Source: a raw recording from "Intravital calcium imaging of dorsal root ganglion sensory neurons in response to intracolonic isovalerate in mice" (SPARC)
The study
The authors image the L6 dorsal root ganglion, exposed by laminectomy, in living mice under isoflurane, with the spine stabilised on a confocal microscope. They test whether isovalerate (200 μM) given into the colon through a rectal catheter changes sensory neuron activity, and whether serotonin signalling is involved, using the 5-HT3 antagonist alosetron, given 10 minutes before isovalerate in a separate group. Males and females were used.

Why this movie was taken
It is one recording of many, collected to compare neuron activity at baseline and after the enema across mice; it was not chosen for what it shows and may be uneventful. This mouse is in the isovalerate enema group, without alosetron. Grey is GCaMP6s in NaV1.8 neurons, brighter when calcium rises. One panel, 370 frames, about 1 per second, 0 to about 375 s; 1.66 µm per pixel. Lightly smoothed, gamma 0.7, one contrast for the whole movie, so brightness cannot be compared between movies. Movement is not corrected. When the enema is given, and which protocol step this file covers, is not recorded.

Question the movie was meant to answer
Does the calcium signal of individual neurons in the ganglion change during the recording, and if so in which cells, when and for how long?

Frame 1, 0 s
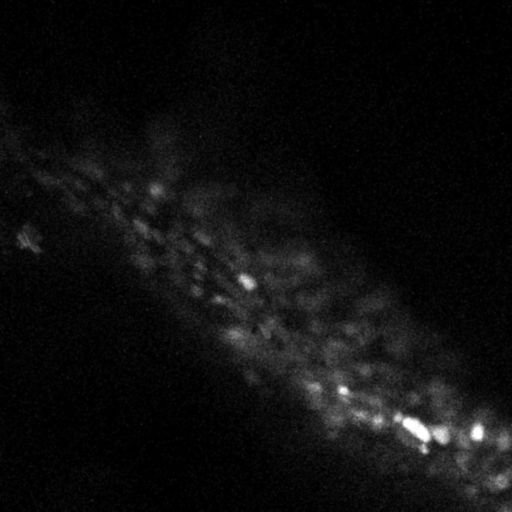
The L6 dorsal root ganglion holds the cell bodies of sensory neurons whose peripheral axons reach pelvic organs, including the colon, as well as skin and muscle, and whose central axons enter the spinal cord. The NaV1.8 neurons carrying GCaMP6s are mostly nociceptors. When spikes invade the soma, voltage-gated channels admit calcium and the reporter brightens, decaying over seconds, so trains of spikes register better than single ones.

Isovalerate is a fatty acid made by gut bacteria. In other work it stimulates enterochromaffin cells to release serotonin, which excites nearby mucosal endings through 5-HT3 receptors. The experiment asks whether that signal reaches these somata; only a minority of them probably serve the colon.

At this moment most of the ganglion looks quiet: the somata are dim and crowded, many blurred by depth, and they give way at one end to faint aligned streaks, probably axon bundles. A few cells stand out, chiefly an elongated profile that may be two touching somata, its rounder neighbour, another soma nearby, and an isolated one mid-ganglion. They could be firing, but high resting calcium, strong reporter expression or surgical injury would look the same in one frame. Only a rise and fall over time can separate these.

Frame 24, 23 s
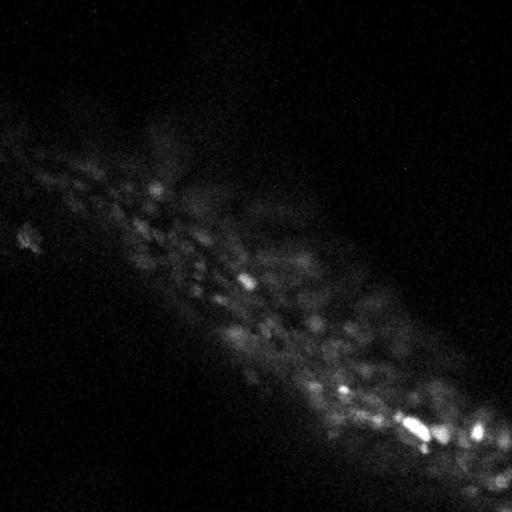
One neuron in the middle of the ganglion probably begins to fire. Its soma, barely distinguishable from its neighbours at first, starts to brighten at about 12 s, climbs unevenly to some two and a half times its resting signal by 20 s, and is still raised at 23 s. The adjacent somata keep their places and brightness, so calcium entry in this one cell explains the rise better than a shift in focus. A stepwise climb held for about 10 s suggests repeated spikes, though slow clearance of calcium could prolong it.

Two other cells brighten earlier and more briefly, a soma on the outer margin and a small one beside the elongated profile, both between about 6 and 10 s; each probably fired a short burst. Because the enema time is unknown, all of this could be spontaneous activity, a response to surgery or input from any tissue the cells serve.

The cells that stood out at the start stay nearly steady. That favours high resting calcium or strong reporter expression over intermittent bursts, although the brightest are near display saturation, which could hide small changes.

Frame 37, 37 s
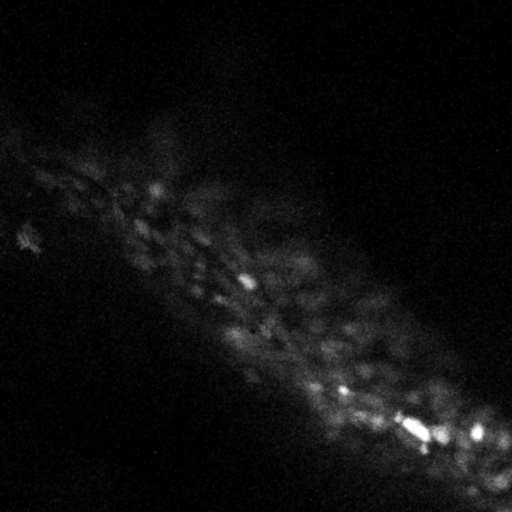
The neuron that brightened at about 12 s now clears its calcium. Its soma is still fully raised at 28 s, fades through 30 to 34 s, and by about 36 s has sunk back among its neighbours. The adjacent somata hold their places, so this rise and fall strengthens the earlier reading of a calcium transient over a focus shift.

The whole event lasts a little over 20 s, with a plateau of more than 10 s and then a decline of several seconds. Probably a train of spikes ended, or slowed, and membrane pumps, the endoplasmic reticulum and mitochondria then removed the calcium. In sensory neuron somata, mitochondria can take up a large load and release it slowly, so the elevation may outlast the firing; the frames cannot separate slow clearance from a tapering spike train.

As it fades, a second neuron joins in: a broader, deeper soma lying toward the small bright soma rises from about 34 s and is near its peak at 36 to 37 s. The two events follow one another in neighbouring parts of the ganglion, but with only two cells this could be coincidence. The persistently bright cells remain steady.

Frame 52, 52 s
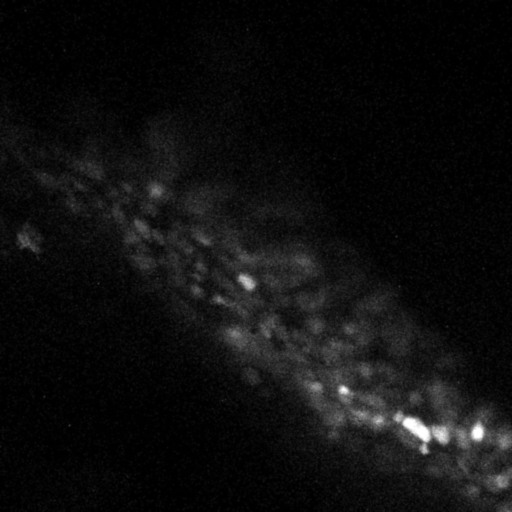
The ganglion passes from a quiet spell into new activity. The broader, deeper soma that rose at 34 s clears its calcium by about 43 s, giving it a transient of under 10 s, and few cells then change until 50 s. Within the last two seconds several start to brighten: the mid-ganglion neuron that fired first begins a second rise at about 51 s, a soma beside the isolated bright one nearly doubles, a small soma between the elongated profile's round neighbour and the bright soma near the edge of view rises sharply, and a faint profile at the axon-bundle end flashes at 52 s. Their starts lie close together, but so few cells could coincide by chance, and their decay is still to come.

The mid-ganglion neuron's repeat means its first event was not isolated; the same cell is being driven again after about 15 s of rest. Most somata stay silent, as expected of nociceptors without a stimulus: in other work only about 4% of ganglion neurons were spontaneously active under anaesthesia (PMC6625980). None of this shows whether isovalerate has arrived.

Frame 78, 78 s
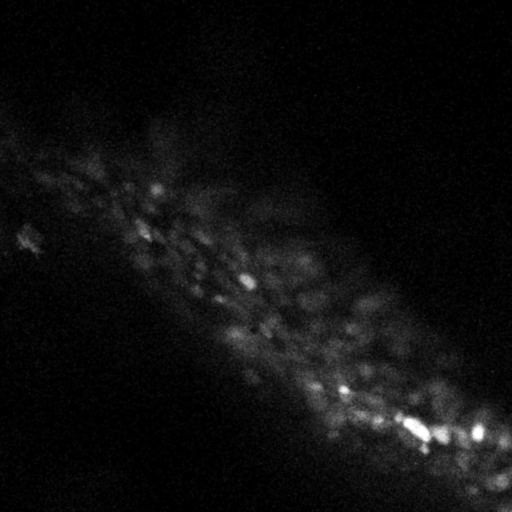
The first mid-ganglion neuron completes a second long calcium transient. Its soma climbs to about two and a half times rest by 60 s, stays raised until about 65 s and fades back by 72 s, nearly the same size and length as its first event. The repetition makes a sustained spike train in this one cell much more likely than a change of depth.

Other cells fire more briefly. The small soma between the elongated profile's round neighbour and the bright soma near the edge of view peaks at about 57 s at twice its resting signal and is nearly down by 61 s. The soma beside the isolated bright one is already back by about 55 s, when another mid-ganglion cell has just shown a rise of about 2 s.

A neuron near the axon-bundle end starts to fire at the close. Its elongated profile is steady through 75 s, then brightens over 76 to 78 s, mostly at one end, while its neighbours outside the adjoining faint profile change little. Activity is scattered over several cells with different timing, so it still looks sporadic, and nothing ties it to the colon.

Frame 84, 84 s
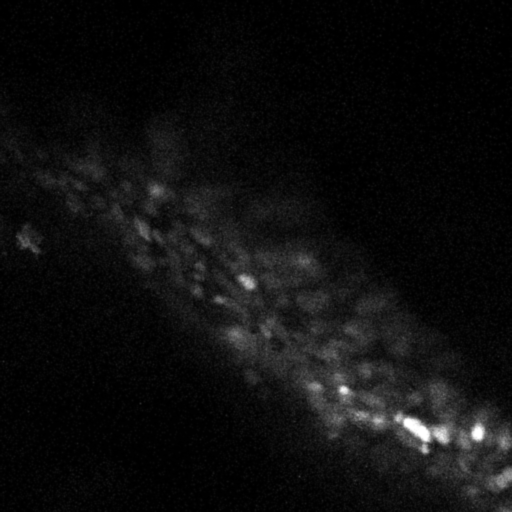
The neuron at the axon-bundle end reaches its calcium peak and begins to recover. The bright end of its profile is nearly four times its resting level at about 79 s, then falls steeply, though at 84 s it is still clearly above rest. A rise over about 3 s and a decay of many seconds fit a brief, intense burst followed by extrusion and uptake.

At the opposite end, a soma cut by the edge of view more than doubles within a single second at 82 s and is already weakening at 84 s. The tissue moves by less than 1 µm, too little to carry a soma into view, so this is calcium entry.

At the same moment smaller rises appear in two somata close to the first mid-ganglion neuron and, more weakly, in a cell touching the small bright soma and in the outer-margin soma seen at 6 s. Five cells changing within about 2 s could reflect a shared input, but most of the rises are slight. The persistently bright neurons stay steady.

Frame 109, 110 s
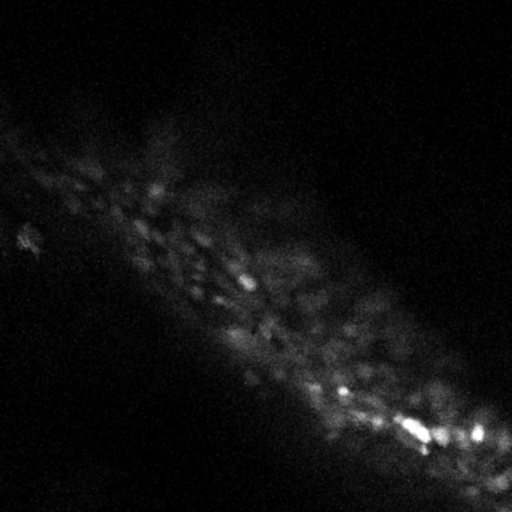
The two neurons that fired at 79 and 82 s clear their calcium. The soma cut by the edge of view decays smoothly from 84 s and is back near rest by about 95 s; the axon-bundle neuron follows a similar course. Smooth decays over about 10 s, with the surrounding cells unchanged, fit pumping and uptake after a spike burst and exclude movement out of view.

Other neurons keep firing in turn. The small soma between the elongated profile's round neighbour and the bright soma near the edge of view brightens repeatedly, near 86, 90, 104 and 110 s, so it is a recurrently active cell rather than one with a single event. A mid-ganglion soma shows a transient at 87 to 93 s, and the cell touching the small bright soma one at about 101 to 105 s.

A dim cell beside the isolated soma rises from 106 s and is about 80% brighter by 110 s. The tissue shifts by about 1 µm in the same seconds, so this cell's rise is less certain. These events are spread in time, without the clustering expected if one stimulus recruited many afferents together.

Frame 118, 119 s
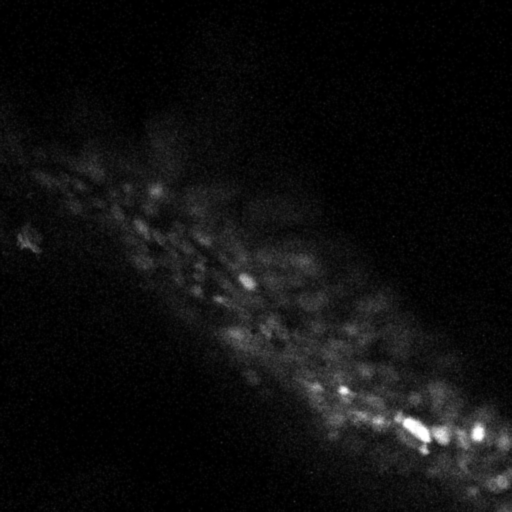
The dim cell beside the isolated mid-ganglion soma fades from its peak at 110 s and is back among its neighbours by about 115 to 117 s. The tissue, which shifted by about 1 µm near 110 s, has only partly moved back by then, so calcium clearance after a burst explains the fall somewhat better than focus, though a contribution from the movement is not excluded.

The recurrently active small soma, between the elongated profile's round neighbour and the bright soma near the edge of view, decays from 110 s and rises again at 119 s. None of the long or strong events seen earlier repeats in these 9 s.

The elongated profile and its neighbours hold their signal; nearly two minutes without a clear decay fits strong reporter expression or sustained high calcium, possibly from injury. The isolated mid-ganglion soma, however, has lost about a seventh of its signal since the start, slowly and without a step, which is not how a burst ends. Without the enema time this mostly sparse firing could be baseline or a weak response.

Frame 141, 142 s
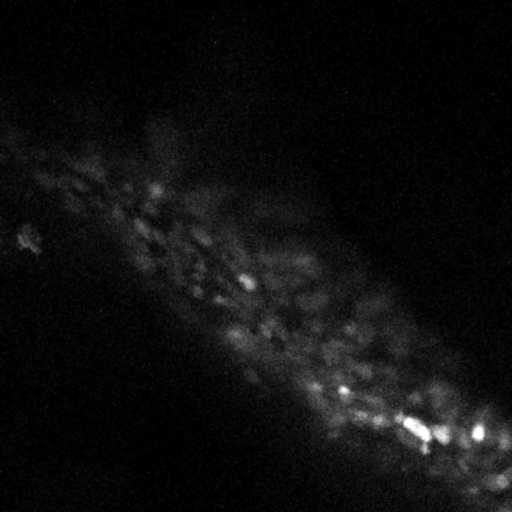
Sparse firing continues in a few separate neurons. The small soma between the elongated profile's round neighbour and the bright soma near the edge of view fires again, reaching about twice its resting signal at 127 s. A faint profile next to the axon-bundle neuron flashes at 130 s and decays within a few seconds, much like its earlier flash at 52 s. The broader, deeper mid-ganglion soma that fired at 34 s rises again at 132 s and clears by about 140 s, so it too repeats, and another mid-ganglion soma is briefly raised at 136 to 141 s.

Their starts are several seconds apart and their neighbours do not follow, which fits independent sporadic firing better than a shared input.

The elongated profile keeps its signal and outline. The isolated mid-ganglion soma continues its slow decline, now about 17% below its starting level, while the tissue around it is unchanged. Activity is not building, and nothing indicates a colonic response.

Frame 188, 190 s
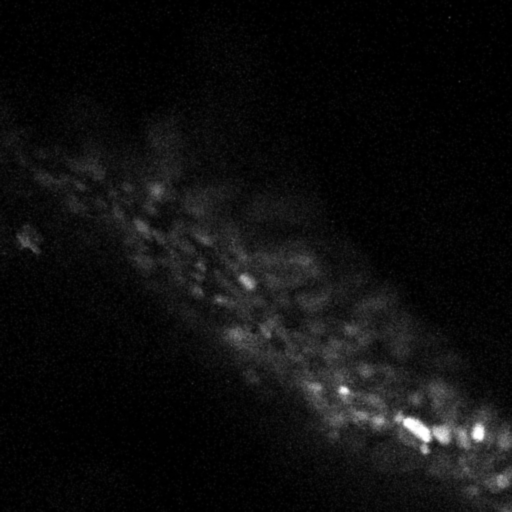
Individual neurons continue to fire at different times, without a common episode. A broad soma on the outer margin doubles at about 151 s and fades over the following 8 s. The small soma between the elongated profile's round neighbour and the bright soma near the edge of view fires near 147, 172 and 189 s, the last a rise to about twice rest that is still high at 190 s; its neighbours hold steady, so this is calcium rather than focus. The cell touching the small bright soma shows low, ragged rises from about 157 to 180 s, as if firing at a low, irregular rate. Shorter events appear in a mid-ganglion soma at 143 to 146 s and in one beside the isolated soma at 176 to 180 s.

The elongated profile and its round neighbour stay steady. The isolated soma has slowly lost nearly a quarter of its initial signal, with no sign of a transient.

Halfway through the recording, a small set of cells accounts for much of the activity, each on its own schedule. That fits spontaneous discharge or separate weak inputs rather than the recruitment of many afferents together.

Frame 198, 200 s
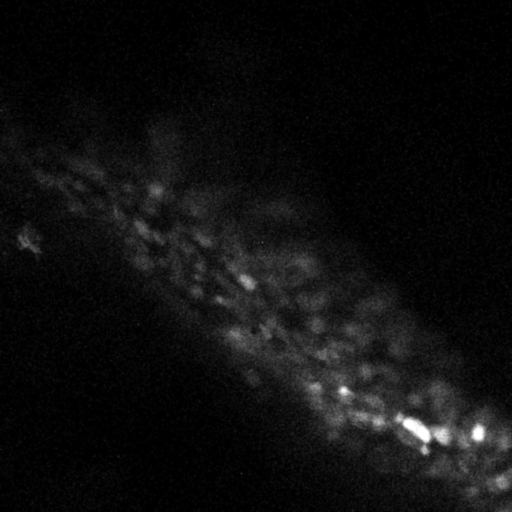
Several mid-ganglion neurons begin to admit calcium almost together. Nothing stands out there at 198 s; over 199 to 200 s the neuron that fired twice in the first 70 s doubles its signal, a soma just beside it more than doubles in about a second, and weaker rises start in a few others, including the dim cell beside the isolated soma. The tissue moves by only about 0.5 µm, and the persistently bright cells and most dim ones do not change, so calcium entry explains the sharpest rises better than focus. Near-simultaneous onset in cells that have mostly fired separately suggests a shared input, though only the first second or two is visible.

Before this, the recurrently active small soma decays from its 189 s peak, with a lesser bump at 195 s, and the faint profile next to the axon-bundle neuron gives another brief flash at 193 s. Neither event spreads. The source of the new input, if there is one, cannot be identified.

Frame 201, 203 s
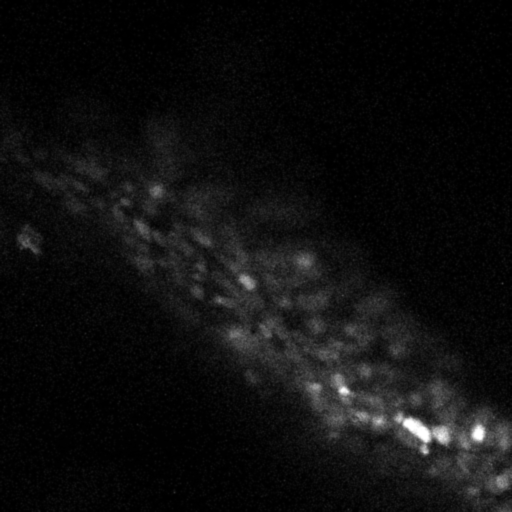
A coordinated episode spreads through the ganglion: at least nine neurons are now raising their calcium within about 4 s. The soma beside the twice-active mid-ganglion neuron peaks at 201 s at nearly three times rest. The outer-margin soma, a soma close to the isolated cell and one near the elongated profile all peak at about 202 s, a small soma toward the axon-bundle end at about 203 s, and the cell touching the small bright soma and a large soma near the edge of view are still climbing at 203 s.

These cells lie along about 0.7 mm of ganglion with silent somata between them, and the persistently bright cells change by less than 4%. A focus shift would not choose cells in this way or lift some of them twofold, so synchronous firing is the best explanation. Such scattered recruitment fits a common peripheral or body event, such as a visceral contraction or movement under light anaesthesia, better than spread from one soma to the next. The frames do not show what the event was, and isovalerate cannot be assumed.

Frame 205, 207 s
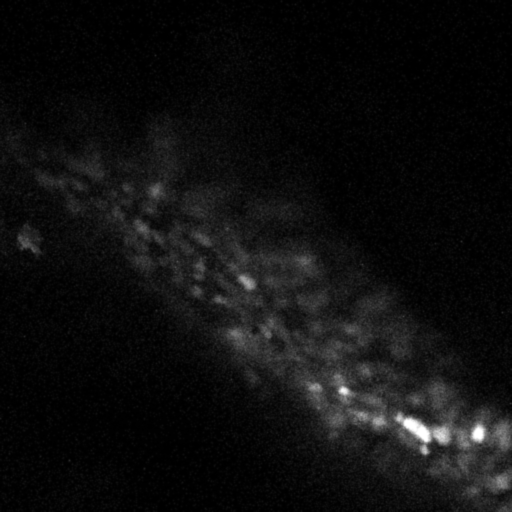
The coordinated episode partly subsides. The outer-margin soma, the one close to the isolated cell, the one near the elongated profile and the small soma toward the axon bundles all fall most of the way to rest between 203 and 207 s, as does the soma that peaked at 201 s. Their matching declines over about 4 s indicate that a short volley of spikes ended in all of them together, leaving extrusion and uptake to remove the calcium.

Two cells lag. The neuron touching the small bright soma peaks only at 204 to 205 s, at about twice rest, and is still partly raised at 207 s. The large soma near the edge of view pauses at 206 s and is climbing again at 207 s. They may receive a longer drive, or lie on slower-conducting or later-excited axons.

The shared decay, with steady bright cells nearby, confirms that the synchronous rise was calcium rather than a change of depth. The source of the volley remains unknown.

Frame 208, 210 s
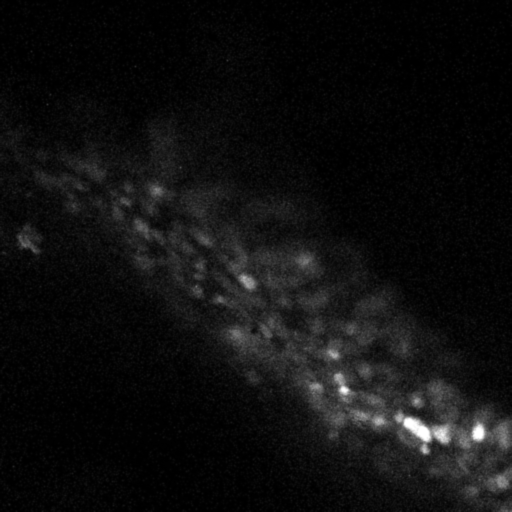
A second coordinated volley begins, about 8 to 9 s after the first. A mid-ganglion soma near the small bright one more than doubles between 208 and 210 s; the neuron touching the small bright soma, which had only partly recovered, returns to its earlier peak by 210 s; and the outer-margin soma and the small soma toward the axon bundles rise again. The large soma near the edge of view is brightest at about 208 s. A cell beside the elongated profile, silent during the first volley, joins at 210 s, while two others active earlier are just starting to rise.

Most of these neurons took part in the first volley. The same scattered cells firing together twice makes coincidence or focus an unlikely cause and points to a shared input that recurs. A rhythmic contraction of a pelvic organ, or a repeated movement, could act in this way in other preparations, but neither is visible here. The persistently bright neurons stay steady, and no link to the colon can be drawn.

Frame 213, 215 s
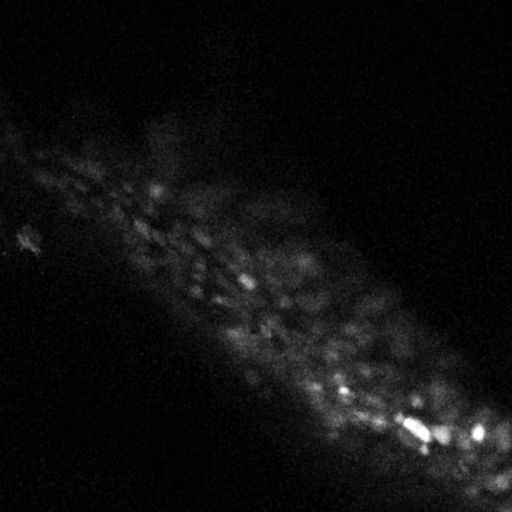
The second coordinated volley peaks and begins to clear. The soma close to the isolated cell and the one near the elongated profile both peak at about 212 s, some 10 s after their first peaks; the outer-margin soma peaks at 211 s, and the small soma toward the axon bundles has been falling since 210 s. The mid-ganglion soma that rose most strongly at 210 s falls to near half its peak signal by 215 s. Extrusion and uptake of calcium, with GCaMP6s's own decay, would give these courses.

Not every cell follows the group exactly. The cell beside the elongated profile is brightest at 212 s and still strongly raised at 215 s, the neuron touching the small bright soma declines only slowly, and the large soma near the edge of view dips and rises again at 214 s. Continued firing is likely in these.

Two volleys in largely the same cells, about 10 s apart, are the clearest sign so far of a shared drive. Its origin, whether colon, bladder, skin or muscle, is not recorded, and the enema time is unknown.

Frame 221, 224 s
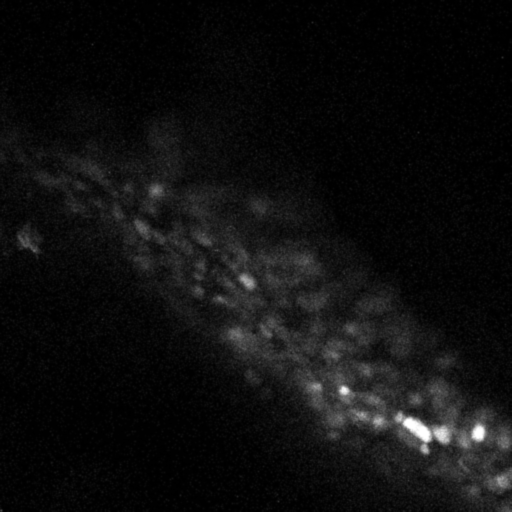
The coordinated episode winds down while new cells join late. The cell beside the elongated profile clears its calcium, falling steeply to about 218 s and reaching rest by about 222 s, so its transient lasted over 10 s. The large soma near the edge of view and the neuron touching the small bright soma each show a last rise at 216 to 217 s and then return to rest by about 222 s. One mid-ganglion soma fires once more, peaking at 220 s.

Meanwhile two dim, deeper somata on the outer margin brighten gradually from about 216 s, one toward the elongated profile and one toward the axon-bundle end; each is at least twice its resting level by 224 s. The dim pair beside the isolated soma also starts to rise. Their slow, uneven climbs and delay of about 15 s after the first volley suggest prolonged, low-rate firing, perhaps from afferents excited later by the same event or by its consequences.

The persistently bright cells do not change. The whole sequence lasts more than 20 s, but its source remains unknown.

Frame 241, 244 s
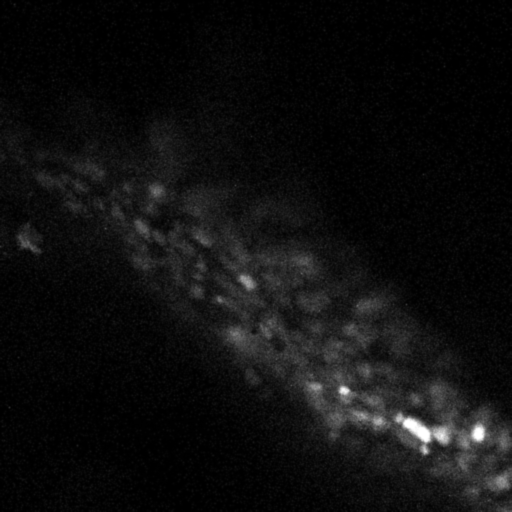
The late-recruited neurons finish their calcium transients. The outer-margin soma nearer the elongated profile peaks at about 226 s, at three times its resting level, then declines unevenly to rest by about 240 s; the one toward the axon-bundle end fades sooner, by about 230 s. With their gradual onsets already seen, both now show a full rise and fall, which supports calcium entry over a depth change.

A dim pair of profiles beside the isolated soma stays raised over the same period, with maxima near 226 and 233 s, and clears by about 241 s. The sequence that opened with two sharp volleys therefore ends in a slower phase carried by other cells, roughly 40 s in all. A lasting stimulus that excites different afferents in turn could do this, as could local chemical signals released by the first firing.

In the last 2 s, a separate broad soma on the outer margin that fired at about 151 s rises again. The cells of the sharp volleys have fallen silent and the persistently bright neurons are steady; no link to the colon can be drawn.

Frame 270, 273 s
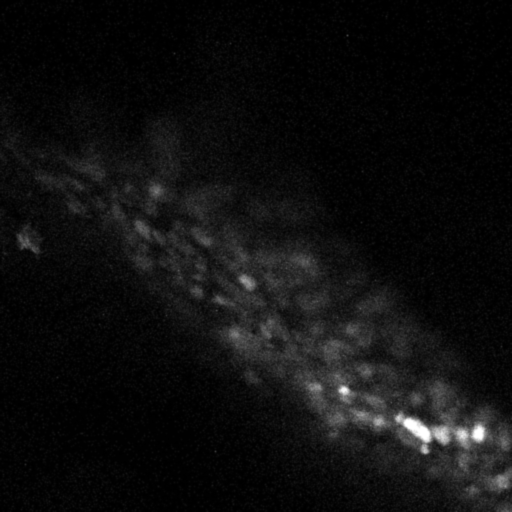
Sporadic firing resumes in single neurons after the coordinated episode. The broad outer-margin soma that rose at 243 s clears within about 5 s. The axon-bundle neuron that fired at 79 s gives a second, smaller transient, starting at about 259 s, peaking near 262 s at just over twice rest and ending by about 268 s, so this cell too repeats. The faint profile beside it flashes at 245, 261 and 268 s.

The small soma between the round neighbour of the elongated profile and the bright soma near the edge of view then begins its strongest burst. It doubles at 266 s, dips at 269 s and climbs to nearly three times rest by 273 s, while the cells on either side keep their position and signal. A rise in two steps points to successive spike trains. The same cell has fired briefly many times already, so this is a longer discharge in an already active afferent.

At 273 s the broad, deeper mid-ganglion soma also starts to brighten. These events fall in different cells at different times, unlike the volleys near 202 and 211 s.

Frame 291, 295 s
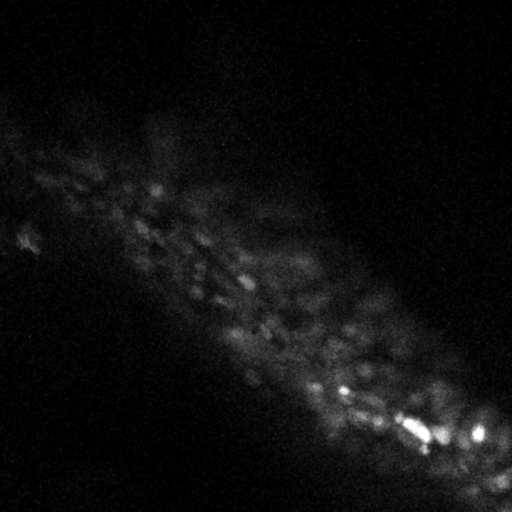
Two neurons that were rising at 273 s clear their calcium and a third fires. The small soma between the elongated profile's round neighbour and the bright soma near the edge of view falls to about half of its peak signal by 278 s and is close to rest by 280 s, with only small rises after that, so its discharge lasted about 14 s from 266 s. The broad, deeper mid-ganglion soma peaks at 275 s, at twice rest, and is nearly down by 280 s.

A soma beside the isolated mid-ganglion cell then brightens from about 284 s, doubles by 287 to 288 s, dips and rises again at 294 s. Two peaks suggest two spike trains in quick succession; the cell gave one short transient at 51 s, so it also repeats. The isolated soma touching this region does not rise with it, which argues against focus.

The isolated soma itself has now lost over 40% of its starting signal, gradually across the recording, while nearby dim tissue is almost unchanged. Falling resting calcium or slow movement of that cell out of the focal plane would fit; general bleaching would dim its surroundings too.

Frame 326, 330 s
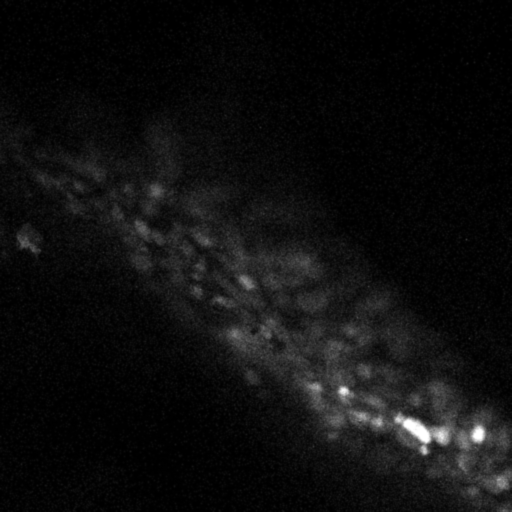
Activity is sparse but not absent. The soma beside the isolated mid-ganglion cell ends its double transient by about 299 s. A soma on the inner side of the elongated profile's round neighbour rises at 295 to 302 s to well above its resting level, and near 297 s two mid-ganglion cells that took part in the volleys at 202 and 211 s show slight, brief rises. The neuron touching the small bright soma, also a member of those volleys, fires modestly at about 308 and 315 s, without the others. The faint profile beside the axon-bundle neuron flashes at 307 and 316 s.

The volley cells can therefore still fire, but the large coordinated episode does not recur. That fits a passing shared input better than a lasting rise in excitability. Isoflurane may also be damping excitability, but this recording cannot test that.

The isolated mid-ganglion soma keeps dimming, to about half its starting level, while the elongated profile holds its near-saturated signal. The loss is slow and continuous, so it does not resemble clearance after a burst.

